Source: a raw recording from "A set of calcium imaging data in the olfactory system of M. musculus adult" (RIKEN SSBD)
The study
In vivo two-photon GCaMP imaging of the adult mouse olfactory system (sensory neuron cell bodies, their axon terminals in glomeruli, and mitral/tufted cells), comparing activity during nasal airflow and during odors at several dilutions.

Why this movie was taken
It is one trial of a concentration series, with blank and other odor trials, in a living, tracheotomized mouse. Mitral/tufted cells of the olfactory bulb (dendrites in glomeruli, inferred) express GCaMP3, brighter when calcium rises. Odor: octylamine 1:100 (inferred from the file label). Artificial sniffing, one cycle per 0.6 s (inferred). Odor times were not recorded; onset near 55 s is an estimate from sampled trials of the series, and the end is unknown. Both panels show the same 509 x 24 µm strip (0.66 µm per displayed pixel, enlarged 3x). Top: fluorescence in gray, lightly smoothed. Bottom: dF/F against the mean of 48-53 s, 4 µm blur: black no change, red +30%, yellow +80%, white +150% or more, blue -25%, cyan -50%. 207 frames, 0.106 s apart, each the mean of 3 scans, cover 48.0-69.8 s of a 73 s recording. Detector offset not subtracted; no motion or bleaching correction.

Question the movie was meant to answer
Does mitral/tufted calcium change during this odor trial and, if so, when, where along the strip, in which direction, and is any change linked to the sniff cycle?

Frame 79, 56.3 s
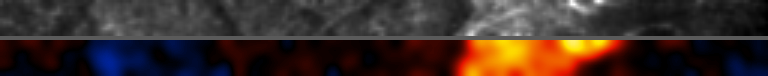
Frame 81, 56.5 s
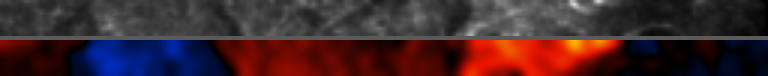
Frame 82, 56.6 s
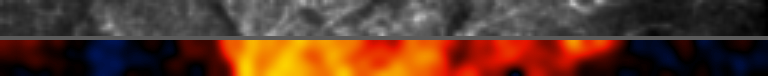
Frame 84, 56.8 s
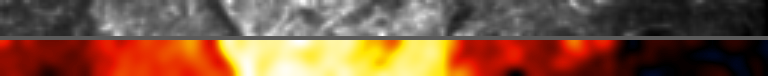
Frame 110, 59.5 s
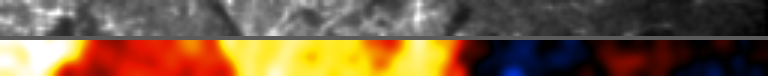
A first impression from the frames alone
One tuft population fires two discrete bursts about 6.4 s apart, silent between them while its neighbours stay active. Frames: the territory rises from 55.9 s to about 55% above its mean, returns to the mean by 57.7 s, sits slightly below it near 59.5 s, then bursts again at 62.5-62.8 s inside the same borders and with the same upper-right hot spot. The other three strong populations stay elevated throughout the gap. From the notes on other trials, the same tufts respond for several seconds, with pulses, at 1:8100, so the stronger stimulus seems to shorten the response of what may be a sensitive glomerulus. Inference: rapid adaptation or depolarization block of high-affinity sensory axons, presynaptic GABA-B inhibition or lateral inhibition could silence it at high concentration. The second burst would then mark odor falling back through its effective range, so that one glomerulus marks both the rise and the fall of odor. Odor-off responses and adaptation at high concentration are known separately. An on/off pair produced by falling concentration is the less familiar reading.

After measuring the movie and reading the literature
Sensitive glomerulus quiet during strong odor, fires at ends
In one trial in one mouse, the imaged patch of smell-centre cells that was most sensitive to an odor fired briefly as a strong puff began and again apparently just after it ended, with no detectable activity in between, whereas a much weaker puff of the same odor kept it active throughout.

The cause is untested: there are no same-dose repeats, stimulus traces or sensory-axon images. What is seen is one trial in one mouse, supported by graded behaviour in two other trials.

The olfactory bulb receives each class of odor receptor at its own glomerulus. One territory, about 312-410 um along the strip, answers octylamine first. At 1:100 it jumps to +110% at 56.1 s, is at baseline by 57.7 s, averages -2% over 58-61 s, and bursts again to +72% at 62.6 s. The bursts share borders and texture (map correlation 0.94-0.95). Drift and repeated frames and clipping do not explain them, averaging three scans cannot create events 6 s apart, and the blank has nothing comparable. The observation stands, except that active suppression in the gap is not shown and neighbour C is not steady: it collapses during the second burst.

At 1:8100 the same territory answers every sniff, up to about +240%, for about 6 s, with no off burst. At 1:300 it sinks to about +42% with sniff-locked pulses, then rebounds to +129%. At 1:100 the middle is gone. So the mid-odor response is ordered by dose in 3 of 3 octylamine trials, an off burst appears in 2 of 3, and a silent middle in 1 of 3.

A separate dim region steps up 5.92-5.93 s after this territory's onset in 4 of 4 odor trials, although onset shifts by 0.85 s. I infer that it marks the odor's end. The blank also has a small step, so a valve or airflow change may contribute, perhaps to the first small off sniff; the larger second sniff appears only at 1:100 and 1:300.

The best reading is overdrive of a sensitive input that recovers as odor clears. Depolarization block of sensory neurons is one candidate (proposed in PMC6045664). Inhibition from other glomeruli is the published account of non-monotonic sensitive glomeruli (PMC11908152). It is weakened, not excluded: at 1:300 the rebound occurs while visible neighbours remain high, but at 1:100 one neighbour falls at that moment and glomeruli outside the strip are unseen. Against simple washout, neighbours stay sniff-locked for over 7 s after the 1:100 odor while this more sensitive territory is nearly quiet within 1.3 s, with a +15% residue. With Pna it rises again late, to +81%, unexplained.

Non-monotonic glomeruli and OFF responses are each known. What may be new is the start-and-stop time course at high dose in one glomerulus; I found no printed mouse example, but the probable source paper could not be read. Deciding tests are repeats, varied odor duration with photoionization traces, sensory-axon imaging of the same glomerulus, and local receptor block.

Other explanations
1) Inhibition from other glomeruli, with release at offset (about 25%). For: at 1:100 C falls as D bursts, and D's weak second sniff (56.6-56.8 s) coincides with C's onset; PMC11908152 models sensitive glomeruli this way. Against: at 1:300 D's off burst occurs with A, B and C at +2.57, +1.15 and +1.20; at 1:100 D starts to fall (56.3-56.4 s) before C rises (56.5-56.6 s), although that fall may be ordinary sniff decay. Pna reduces D with B and C near zero, but A is at about +0.4 to +0.5. Glomeruli outside the strip are unseen.
2) Presynaptic (GABA-B, dopamine) inhibition or block in M/T dendrites. Not separable from sensory-neuron block here; about 20%.
3) A true off-excitation circuit. The off map equals the on map, and there is no off burst at 1:8100, but a dose threshold could explain that. About 10%.
4) Valve or airflow pulse. Other regions bump at offset with Pna and at 1:8100; the blank shows D going from -0.14 to +0.09. It may explain the first off sniff (+0.17 at 1:100), but the larger second sniff appears only at 1:100 and 1:300. About 10%.
5) Ordinary adaptation. Explains decay, but the return at odor removal needs recovery within about one sniff. Pna shows D recovering late to +0.81 at 66-69.8 s, unexplained by any account here.
6) Imaging or processing artefact: below 2%.

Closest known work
NEAREST OPENED: PMC11908152 (passages read): awake-mouse M/T glomeruli; more sensitive glomeruli show increasing-then-decreasing dose responses, attributed to interglomerular inhibition. Same: a sensitive glomerulus loses response at high dose. Different: amplitude in a 1.2 s window, described as not rapid adaptation; no post-odor burst in the passages read. Left as new: the time course, a start burst, a silent middle and an end burst at the strongest dose, in one trial.
PMC6045664 (passages read): mouse sensory-axon imaging; Ano2 truncates strong responses, proposed via depolarization-induced Na channel inactivation. Same: proposed block at high dose. Different: no on/off pair in the passages read.
PMC3578271 (passages read): mouse juxtaglomerular neurons, and 2% of responding glomerular regions, give OFF responses, verified by varying odor duration. Different: OFF alone, not a dose-produced pair.
PMC6397952 (passages read): M/T units signal increments or decrements of concentration; either direction, not both in one channel.
PMC9925048 (passages read): locust receptor neurons have offset motifs that vary little with concentration.
PMC4585128 (abstract only): glomerular habituation after 30 s odor reflects reduced input.
A 2022 Drosophila larva paper on depolarization block with OFF responses is recalled from memory as the closest mechanism; not found, not tested.

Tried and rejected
Motion and duplicates and clipping: nothing that could make the bursts. Averaging: each frame is the mean of 3 scans; this can blur timing by about 0.1 s but cannot create bursts 6 s apart. Excerpting: the movie starts at 48 s and is one narrow strip; earlier activity and other glomeruli are unseen. Scaling: detector offset is not subtracted, so percentages are approximate, but D's baseline is equal in the three octylamine trials (0.186, 0.181, 0.182); display scale differs for Pna and blank, so amplitudes there compare only as dF/F. Blank as null: no comparable event. Spill-over from C: D sub-regions, including one far from C, show the same pattern. Suppression in the gap: the gap map correlates at -0.60 with the on-map, but the pre-odor null gives -0.27 at 1:100 and -0.46 in Pna, so it is not established. Sniff modulation as a test of block: inconclusive, baseline modulation is tiny. 1:900 could not be opened. Last search refused at the limit.

